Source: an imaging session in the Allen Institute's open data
# Ten somatostatin cells, six favourite pictures: selective interneurons in the visual cortex of a passive mouse

Somatostatin (Sst) interneurons are often drawn as a single unit that sums nearby excitation and hands back inhibition. Ten of them, watched together in one patch of primary visual cortex, did not behave as a single unit. They divided their preferences among six of eight photographs. Read separately, they identified a quarter-second flash 60% of the time. Added together, they managed 20%, no better than one cell alone.

The picture was only one of the things that set the size of a response. A cell's calcium signal, though not necessarily its firing, was 60% larger if the previous picture had also suited it. Six cells responded about half as strongly again when the mouse walked, and their activity was already climbing as it set off. Yet walking in front of a blank screen did almost nothing to those six. And the photographs used only a small part of the cells' range of calcium signals, as a film at the end revealed.

## The cells and the experiment

From other work, Sst cells in the upper cortex are known to draw most of their excitation from nearby pyramidal neurons and to inhibit those neurons' dendrites. They help suppress responses to large stimuli (Adesnik and colleagues, 2012). They also inhibit, and are inhibited by, VIP interneurons, which are active during locomotion. Their excitatory synapses facilitate, starting weak and strengthening during a burst, so the inhibition they supply arrives with a delay (Stachniak and colleagues, 2023, in somatosensory cortex).

The cells described here lay 275 micrometres deep, probably in lower layer 2/3, in a male mouse aged 161 days. They expressed the calcium indicator GCaMP6f and were imaged 31 times a second for 75 minutes. The mouse had been trained to lick when a repeating picture changed, but on this day it only watched and received no reward. It had met these eight pictures in just one earlier session, so they were neither new nor well learned.

For an hour, pictures appeared for 250 ms every 750 ms. Each was repeated about a dozen times before another replaced it. There were 354 changes, and 204 flashes were left out. Five minutes of grey screen came before and after, followed by ten showings of a 30-second film. The mouse was mostly still. It walked on its disc for 9% of the picture hour, in short bouts at about 4 cm/s.

A response below means the rise in fluorescence from just before a flash to around its peak, as a percentage of resting fluorescence. Ranges in brackets are 95% confidence intervals.

## Cells in one patch prefer different pictures

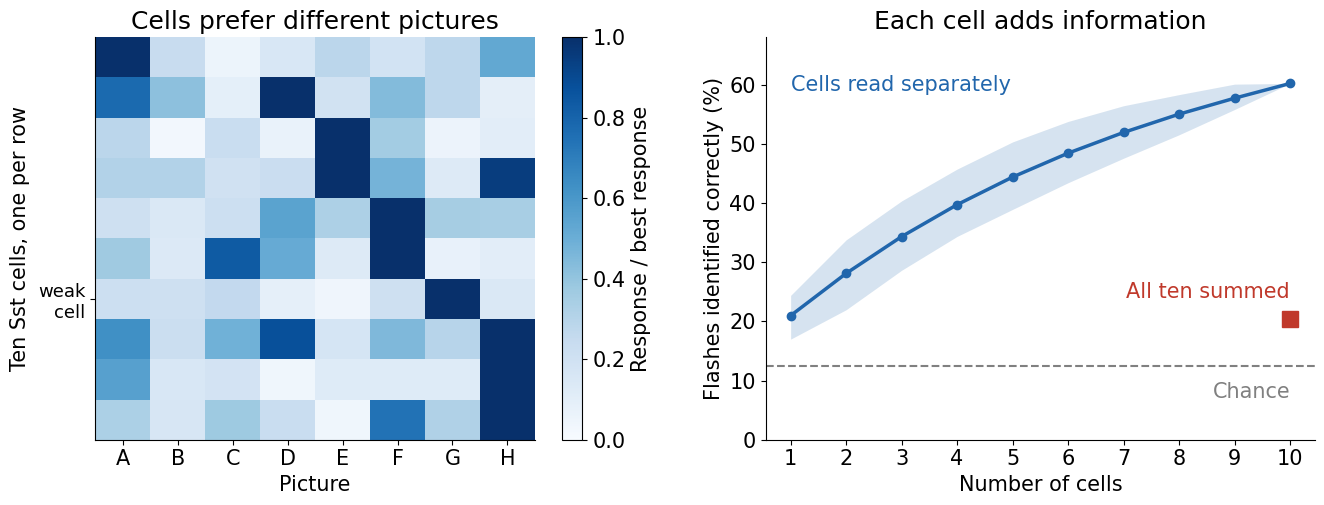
Nine cells responded clearly, with rises of 7–17% to their best picture, and had five favourites among them. The tenth, which supplied the sixth favourite, reached only 2%. Eight of the nine began to respond 85–130 ms after a picture appeared, and one was quicker, at about 60 ms. All nine peaked near the end of the flash, at 240–310 ms. Averages across cells refer to these nine unless stated otherwise.

The cells were broadly responsive but far from indifferent. Six responded to at least six of the eight pictures, yet the typical cell gave 3.3 times as much to its best picture as to the average of the rest. All ten told pictures apart better than in any of a thousand shuffles. In nine of the ten, the profile across pictures was nearly the same in both half-hours, with correlations of about 0.85 or more.

The average correlation between two cells' profiles was only 0.10. Close neighbours tended to be more alike, at 0.30 for the 12 pairs within 100 micrometres against zero for the rest, although the very closest pair had unrelated profiles. Flash-to-flash fluctuations in the still mouse were mostly private, with an average correlation of 0.13 once the surrounding tissue's signal was removed.

Each added cell therefore brought new information (right panel, where shading spans different choices of cells). With chance at 12.5%, one cell identified the picture on 21% of held-out flashes, three cells on 34%, five on 44% and ten on 60%. The curve was still rising at ten. Averaging five flashes brought it to 78%.

The surrounding mesh of labelled axons and dendrites carried picture information too, enough for 45% with some help from stray screen light. But its responses were about a quarter the size, and subtracting it fully left the cell bodies at 58%.

The likely explanation is that each Sst cell weights a different sample of pyramidal neurons, or looks at a slightly different part of the scene. This session cannot separate the two. Calcium imaging is also known to make cells look more selective than electrical recording does (Siegle and colleagues, 2021). That could inflate the ratios, but it would not give cells different favourites. Pooling blunted the preferences without erasing them, as the summed response to the best picture was 1.6 times that to the rest. A pyramidal cell contacted by all ten should thus receive less picture-specific inhibition than one contacted by only a few.

## A cell's recent past enlarges its next signal

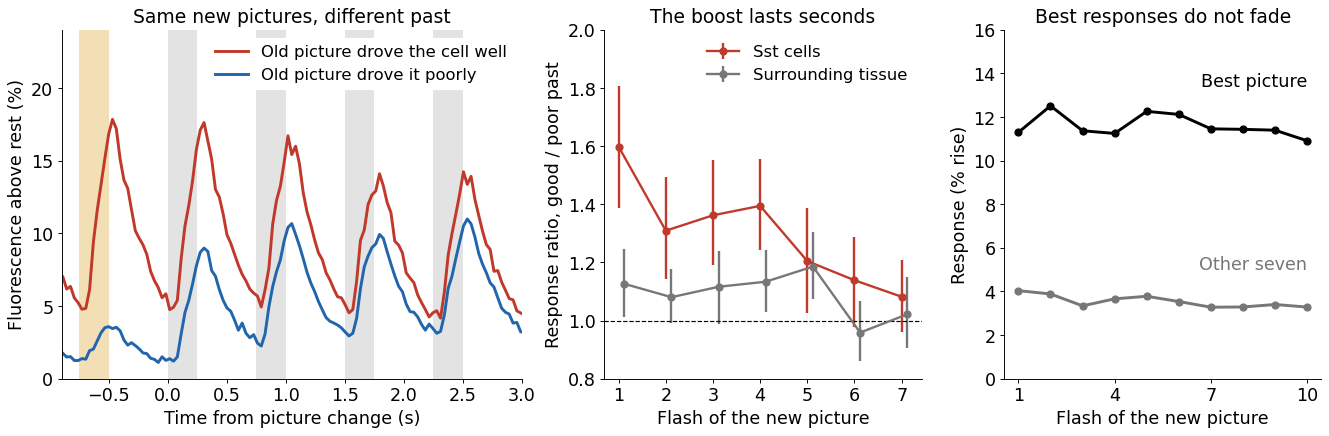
A neuron that has just been driven hard might be expected to respond less. These cells showed the opposite. The left panel follows changes to pictures in the better half of each cell's ranking. When the outgoing picture had been one of the cell's best two, the response to the incoming one was 1.60 times (1.39–1.81) as large as when it had been one of the worst four. This is the extra rise on top of whatever fluorescence remained.

All nine cells showed the effect, with ratios from 1.2 to 2.1. It was still 1.39 on the fourth flash of the new picture and had faded into the noise by the sixth, about four seconds after the change. It held in the still mouse (1.67), and shuffling the order of pictures never produced more than 1.28.

The boost belonged to the individual cell. The surrounding tissue showed a ratio of only 1.13, and an outgoing picture that suited the other cells gave no consistent benefit. A general wave of arousal does not fit that pattern.

Two mechanisms do fit. Facilitating synapses, or a lingering rise in excitability, could leave a recently active Sst cell ready to fire more. Inhibition would then carry a few seconds of visual history. Alternatively, leftover calcium could move the indicator onto a steeper part of its range, so that the same spikes give more light.

The second explanation is a serious one. If fluorescence is assumed to grow as the square of calcium, from almost nothing at rest, the ratio falls to 0.97. Milder assumptions leave 1.1–1.4. The measurement therefore shows that each cell's calcium signal holds a trace of its recent drive for seconds. Whether that trace changes its firing needs an electrode.

## Favourite pictures hold up on average, and surprises add little

Between the first flash and the fifth to tenth, the response in the surrounding tissue fell by 22%. The cells' average response to their best pictures held steady, at 11.2% and then 11.6% (right panel above), while that to the other seven pictures fell by 15%. Identification improved from 52% on the first flash to 61% on the repeats.

The averages hide real differences. The fall for the other pictures came mainly from two strongly responding cells, without which it disappeared, and only three of the nine became clearly more selective with repetition. Across all pictures, three cells weakened, by 14–37%, and three strengthened, by 25–40%. A mixture of depressing and sensitising Sst cells has been reported with sustained stimuli (Heintz and colleagues, 2022).

The carry-over may contribute, and the same doubt about the indicator applies. A favourite picture would keep renewing its own boost, while a poor picture would lose whatever it inherited.

As a group, the cells hardly announced a change. Their summed response to a change exceeded that to a repeat in only 55% of comparisons, where 50% is chance. The best weighting of cells reached 70%, mostly through one cell that responded 58% more to changes. The mouse seemed equally unmoved, since its pupil did not widen after a change.

No cell responded to a missing flash. Fluorescence simply went on falling, from 2.9% to 1.3% above rest. Nor did the pause restore the next response, which was 0.95 of normal (0.87–1.03), or 0.83 after allowing for the decaying tail of earlier flashes. VIP cells in this task ramp up during omissions of familiar pictures but do so little for novel ones (Garrett and colleagues, 2020). These Sst cells gave no sign of expecting anything. They followed what was on the screen.

## The film reveals how much was held in reserve

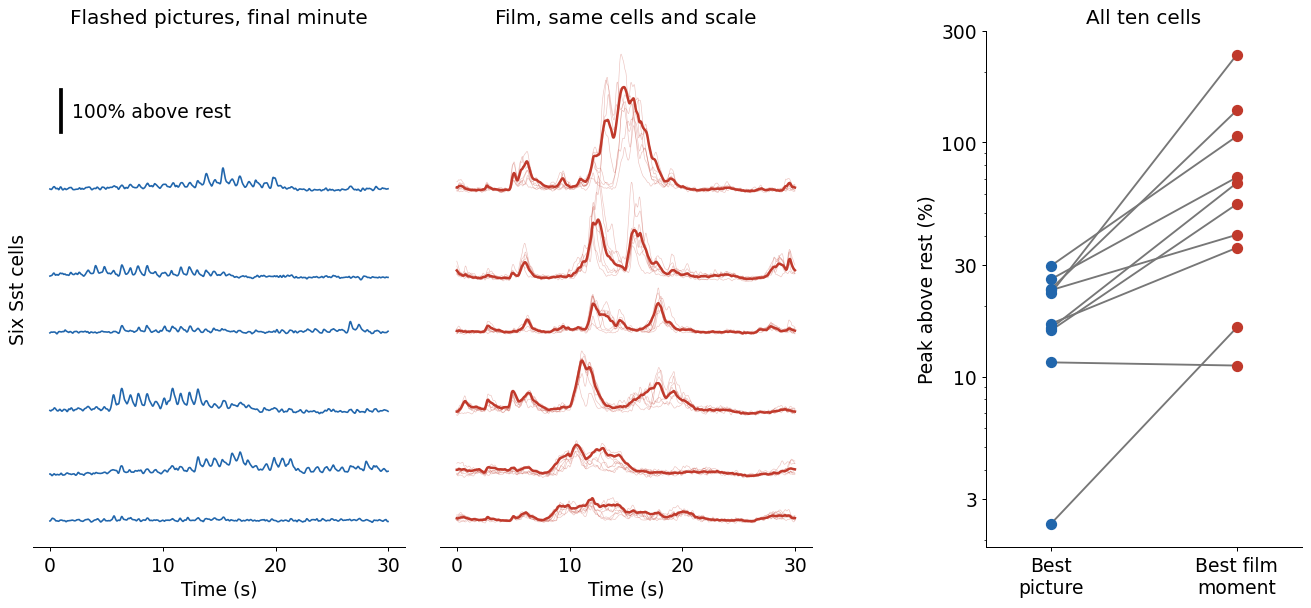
The film produced far larger signals in the same cells. In the figure, thick red lines are averages of ten showings and thin lines are single showings with little or no walking. The best moment of the film raised fluorescence a median 3.5 times as high as the best picture had in the last quarter of the picture hour. Nine of the ten cells gained, by factors of 1.7 to 10. The strongest averaged about 240% above rest, against 23% for its best picture.

Sharp rises in calcium tell the same story. A cell produced about 0.1 per minute on the grey screen, 3.4 during pictures and 31 during the film. These counts miss small responses, so they are not firing rates.

Walking was not the cause. With the mouse still, the eight cells that followed the film best averaged 17% above rest, against 5% in the last ten minutes of pictures. Nor was it a slow change in the preparation, because the same cells sat at 2% during the grey screen in between.

These eight repeated their pattern from one showing to the next, with correlations of 0.56–0.84. They were more alike here than with pictures, correlating with each other at 0.5. Two-thirds of their activity fell in one nine-second stretch, within which different cells peaked at different moments. The ten cells together identified which of the film's 30 seconds was playing 69% of the time, with chance at 3%.

Duration is probably much of the explanation. A cell that takes 100 ms to start has barely begun when a flash ends, whereas a film gives facilitating synapses and calcium seconds to build. The steepest quarter-second rise during the film was only a median 1.7 times that to the best flash, so the peaks probably overstate the gain in firing. Motion and contrast may also matter, since Sst cells favour high contrast (Millman and colleagues, 2020). Continuous stimulation alone was not enough, because during one five-second passage the cells fell back to 3% above rest.

## Walking amplifies vision, but does little without it

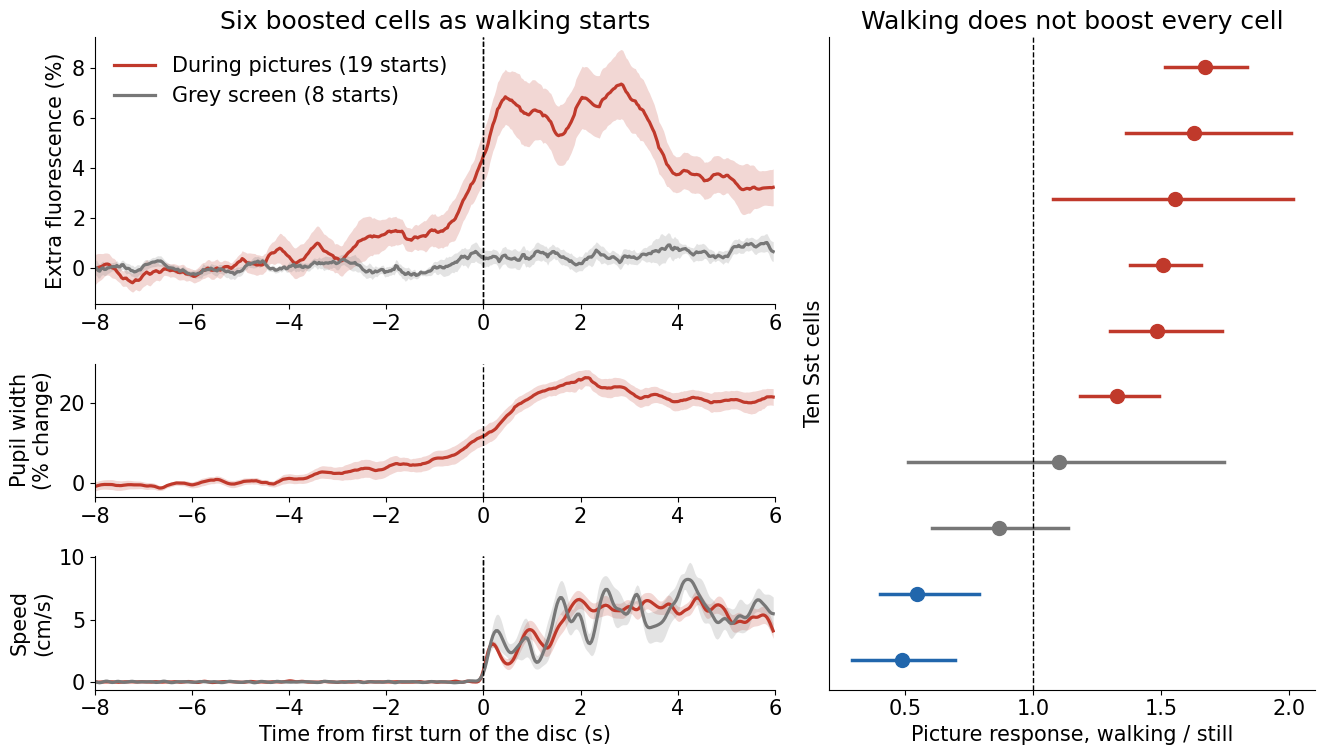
During walking, six cells responded 1.3–1.7 times as strongly as they did to the same pictures in nearby still periods. The gain appeared both early and late in the hour and survived full subtraction of the surrounding tissue. It did not make the pictures easier to identify, as accuracy was 60% in both states.

The gain needed something to act on. In the first five seconds of a bout during pictures, these six cells rose 5.6 percentage points (4.2–7.1) above their usual level for that picture. On the grey screen, at the same walking speed, they rose 0.5 points (0.1–0.9). Walking also shifts the brain under the microscope, and allowing for that lowered the gains to 0.9–1.5. But the shift was similar on the grey screen, which argues against a movement artefact.

This agrees with the finding that locomotion raises Sst activity during visual stimulation but largely fails to in darkness (Pakan and colleagues, 2016). Here a lit but featureless screen acted like darkness. Probably these cells inherit the gain from pyramidal neurons whose visual responses grow during locomotion, and that extra excitation outweighs any inhibition from VIP cells.

The other four cells did not share the gain. Two gave roughly half their usual response during walking, but neither reduction is secure. One vanished when gaze and pupil size were taken into account, and the other when its raised level between flashes was.

The cell that nearly ignored the pictures seemed tied to movement, though it also responded reliably to one moment of the film. Eleven of its 13 largest transients came during or within two seconds of walking, periods that filled only 16% of the session. Five of them occurred on the grey screen. It may belong to a different Sst subtype, although one cell cannot establish that.

## Activity climbs just before the first step

The six boosted cells did not wait for the disc to turn. In the last half-second before it moved, they were already 3.3 points (1.9–4.9) above their level a few seconds earlier, allowing for the picture on the screen. The rise appeared before 16 of 19 bouts.

There was a hint of an earlier start. Between two seconds and one second before a bout, they were up by 1.3 points (0.4–2.4), but this was not reliable across all ten cells or when bouts after shorter pauses were included. The pupil, which could be tracked well for the first 44 minutes of pictures, had widened by 5% over that interval, on its way to 20% during walking.

Plausibly, the change of brain state that precedes walking has already turned up the cells' visual drive. Small postural movements that do not turn the disc could also contribute.

A wide pupil alone did not reproduce the effect. In the still mouse, the third of flashes with the widest pupil had a pupil 17% wider than the narrowest third, though well short of its size during walking. Responses were 4–12% smaller, depending on how earlier flashes and recent walks were allowed for. Yet the six cells responded 14% (7–20) more while the still mouse's pupil was widening than while it was narrowing. Rising arousal may therefore supply part of the gain, even without a step.

Rapid eye movements clustered around walking too. Of 102 detected, 54% fell in the tenth of the time spent in or next to a bout. Allowing for gaze direction left the six cells' gain at 1.3–1.7.

## What looks like learning is probably focus

In other experiments, Sst responses grow over days as a stimulus becomes familiar (Hayden and colleagues, 2021). A second day with new pictures is a natural time to look for that growth, and several cells did respond far more by the end of the hour. Among the nine, late responses ranged from 0.4 to 4.1 times their early size in raw light.

However, the cells' resting brightness changed in step. Five became two to three times brighter against their surroundings, three dimmed to between a third and about a half, and one barely changed. The change in brightness predicted the change in response with a correlation of 0.96, and the response of the surrounding tissue hardly changed. The focal plane most likely crept, bringing some cells into view and losing others.

The cells' preferences largely withstood the drift. A readout learned in the first half-hour identified 61% of flashes in the second. One cell, though, tripled its response to one picture while that to its former favourite fell by a third. Focus alone should not do that, so real plasticity is possible, but this session does not demonstrate it.

All of this comes from ten cells in one mouse on one day, with no pyramidal or VIP cells recorded beside them. Within those limits, nine of the ten Sst cells kept a stable profile of visual preferences, while the size of their signals varied with the last few seconds of input, with the kind of stimulus, and with whether the animal was moving.

